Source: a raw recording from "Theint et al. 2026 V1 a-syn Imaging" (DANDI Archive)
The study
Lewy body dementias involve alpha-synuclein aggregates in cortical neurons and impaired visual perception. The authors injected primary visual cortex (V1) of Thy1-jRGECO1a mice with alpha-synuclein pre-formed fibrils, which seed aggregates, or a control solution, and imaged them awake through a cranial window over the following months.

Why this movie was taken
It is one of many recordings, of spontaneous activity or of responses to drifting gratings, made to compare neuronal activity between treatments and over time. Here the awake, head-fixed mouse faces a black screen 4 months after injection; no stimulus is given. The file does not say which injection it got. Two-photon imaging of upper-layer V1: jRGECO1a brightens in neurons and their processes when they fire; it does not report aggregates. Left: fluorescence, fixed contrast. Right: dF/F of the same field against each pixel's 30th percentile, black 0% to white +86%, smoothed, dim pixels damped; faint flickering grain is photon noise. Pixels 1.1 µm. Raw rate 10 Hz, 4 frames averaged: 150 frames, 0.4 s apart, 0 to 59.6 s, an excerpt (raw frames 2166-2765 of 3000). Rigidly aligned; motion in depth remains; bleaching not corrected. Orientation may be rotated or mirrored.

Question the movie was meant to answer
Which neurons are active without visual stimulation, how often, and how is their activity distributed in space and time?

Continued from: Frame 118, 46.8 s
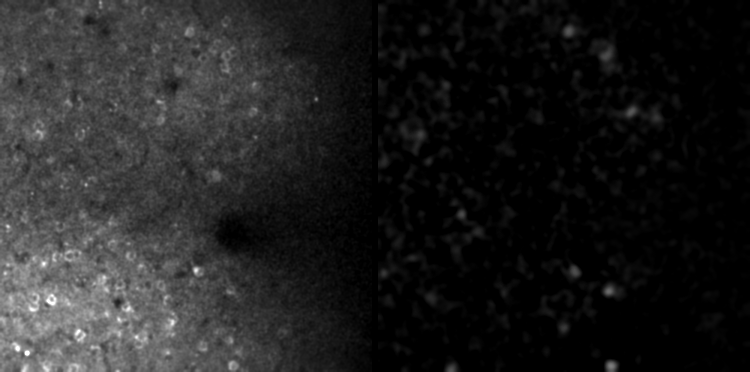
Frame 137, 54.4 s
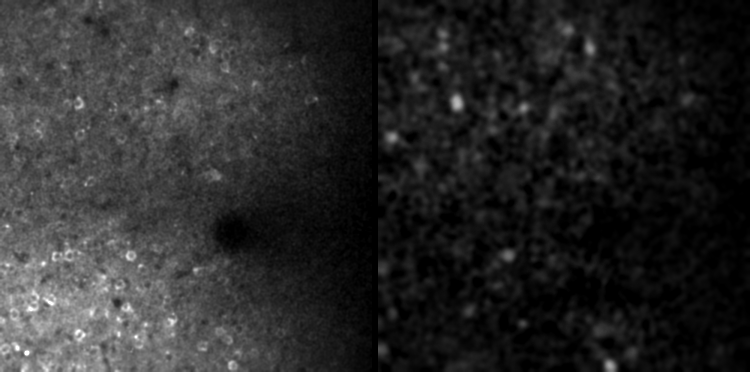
The network alternates between low-level diffuse rises and intense bursts in single cells, while one sparse-region pair again takes turns. The edge neuron that was weakly raised at 46.8 s peaks at 47.2 s, at about +145%, and is gone by 48.0 s. The first member of the pair, the neuron that burst from 42.8 to 46.0 s, fires intensely at 48.8 s, is still bright at 49.2 s and quiet at 50.4 and 52.0 s, then fires again at 53.2 s with its neighbour weakly raised. By 54.4 s the first is at baseline while the neighbour has strengthened. Both rings stay visible, so these are separate cells with different firing rather than one cell moving in depth.

At 52.0 s a cluster-margin neuron fires as three vessel-side cells brighten. One of these climbs to about +130% at 52.4 s, the strongest signal in the field, and has largely faded 0.4 s later, as a real burst would. The weaker two, between vessel and cluster, appear as other outlines change, so a recurring depth position could reveal them.

A dim-flank neuron more than doubles its fluorescence from 50.0 to 50.4 s and again at 52.4 s, which favours repeated firing, although its ring had newly come into view. Neuropil is raised again at 54.4 s with several scattered somata, perhaps through renewed recurrent or arousal-related drive.

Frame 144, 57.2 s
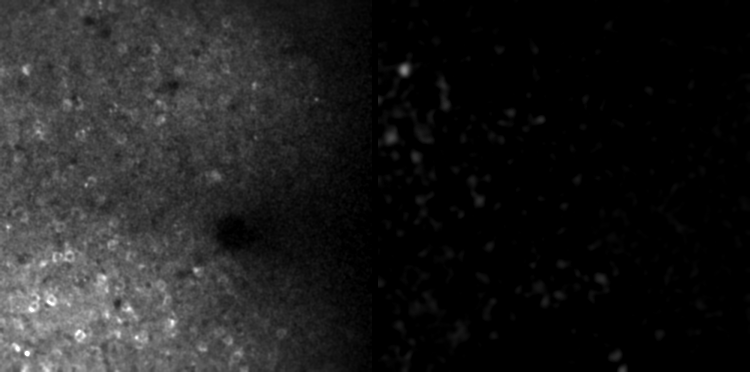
The network keeps passing single bursts among sparse-region neurons, and their timing is partly separate from the neuropil. After the diffuse rise collapses by 54.8 s, one soma there builds weakly to 55.2 s and fades. A second, already rising at 55.2 s, fires intensely at 55.6 s, to about +130%, and has largely faded by 56.0 s. Then a third, the neuron that burst at 30.8-31.2 s, doubles its fluorescence at 56.0 s, filling its soma, while weaker signals appear at the cluster's edge and between vessel and cluster. By 56.4 s the third cell keeps about two fifths of its signal, as expected of calcium clearance with this fast indicator. The vessel-side signals vanish, which depth movement may explain.

A neuron near the sparse corner is faintly raised at 56.4 s, peaks at 56.8 s with the neuropil and stays moderately bright at 57.2 s, when neuropil is nearly dark. Spiking that continues briefly past the peak fits this course. The burst may share recurrent or arousal-related drive, but the calcium remaining in one soma after neuropil falls shows that its signal is not merely a field-wide fluctuation.

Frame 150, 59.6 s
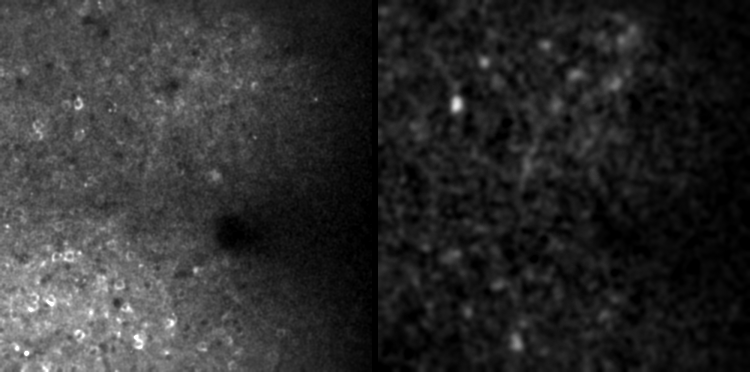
One sparse-region neuron, the neighbour that strengthened at 54.4 s, fires two bouts as the wider network climbs from near-silence into a diffuse rise. It lights by 57.6 s, just as the corner neuron falls to baseline, and stays at about two thirds of that level through 58.4 s, longer than calcium would take to clear, so it probably keeps spiking. After nearly reaching baseline at 58.8 s, it brightens at 59.2 s and is strongest at 59.6 s, while its touching partner stays silent. Its first bout starts while neuropil is almost dark, so field-wide drive is not required; its second overlaps the rise, when recurrent or arousal-related input could add to its firing.

A cluster neuron stays active from 58.4 to 59.6 s while neuropil falls and recovers, which favours continued spiking. The neuron between vessel and cluster is less secure: it peaks at 58.0 and 58.8 s, when neuropil is low and other outlines change, and vanishes as neuropil rises, so depth movement probably gates its signal.

At 59.6 s several weaker somata join. A faint thread among them could be an active dendrite, or one moving into focus.

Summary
Upper-layer V1 neurons, mostly pyramidal cells in this kind of mouse, kept firing without visual stimulation. Recurrent, thalamic and arousal-related inputs are the likely drive, but none was measured. jRGECO1a signals in Thy1 mice halve in about 110-180 ms (PMC6181368), so most flashes lasted one or two frames, and longer ones imply continued spiking. Firing was sparse: typically two somata per frame exceeded +50%, and the active set changed within seconds, from two strong cells at 0.0 s to single intense bursts at 31.2, 52.4 and 55.6 s. The broadest event came at 24.4 s, with about 14 somata and neuropil up about 25%; smaller ones came at 21.6, 33.6 and 39.6 s. Sustained neuropil rises ran from 4.8 to 6.4 s, 8.8 to 10.0 s and, more weakly, 40.8 to 42.8 s, between near-silent moments such as 2.4 and 35.2 s. The imaged plane changed abruptly at 24.4 s and stayed different until about 34 s, and smaller depth changes recurred, so some apparent activations are uncertain. I saw no clear lasting trend in activity.

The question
The movie answers this partly. Active neurons lie in the sparse region, in and around the dense cluster and beside the presumed vessel. Roughly 110 candidate somata crossed +50% at least once, about half of them only once. Repeated activity is best supported where a visible soma fires over several frames: one sparse-region neuron at 8.0, 10.0, 42.8-46.0, 48.8 and 53.2 s, its neighbour at 8.8, 22.4, 54.4 and 57.6-59.6 s, and others at 3.2, 4.8 and 20.4 s or at 31.2 and 56.0 s. A cluster-margin soma is active at 0.0, 7.6, 14.4, 24.0-24.8, 43.6 and 52.0 s. Bursts are mostly staggered, with occasional wider co-activity. Exact rates and synchrony cannot be given: depth movement hides and reveals cells, the excerpt lasts one minute, and silence on the dim flank is uninformative. With treatment unknown, nothing here bears on alpha-synuclein.

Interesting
1. Two adjacent sparse-region neurons take turns: first, neighbour, first at 8.0, 8.8 and 10.0 s, then the first bright at 43.6 s and its neighbour at 59.6 s. Both rings stay in view, so depth shifts do not explain it, and they probably have partly separate inputs. The overlap is no lower than chance, so mutual suppression is not shown. I am fairly confident. Paired recording could test coupling.

2. Vessel-side signals have two sources. The neuron between vessel and cluster seems to recur about a dozen times, but its brightness follows outline changes elsewhere in the field, so depth movement probably produces much of this. Two somata flanking the vessel instead peak together at 17.2 and 24.4 s, when neuropil is high, and could share input, although 24.4 s is also when the plane shifts. Two coincidences are few. A stable co-expressed fluorophore would separate firing from depth.

3. Neuropil and somatic firing partly dissociate: neuropil rises at 9.6 and 36.0 s with few strong somata, while somata fire at 36.8 and 57.6 s in near-dark neuropil. Overall the two are moderately correlated. Neuropil may carry long-range or out-of-plane input, but its swings are mixed with depth movement. Confidence is low to moderate. Depth-corrected imaging of labelled axons, with pupil and running recorded, could test this.

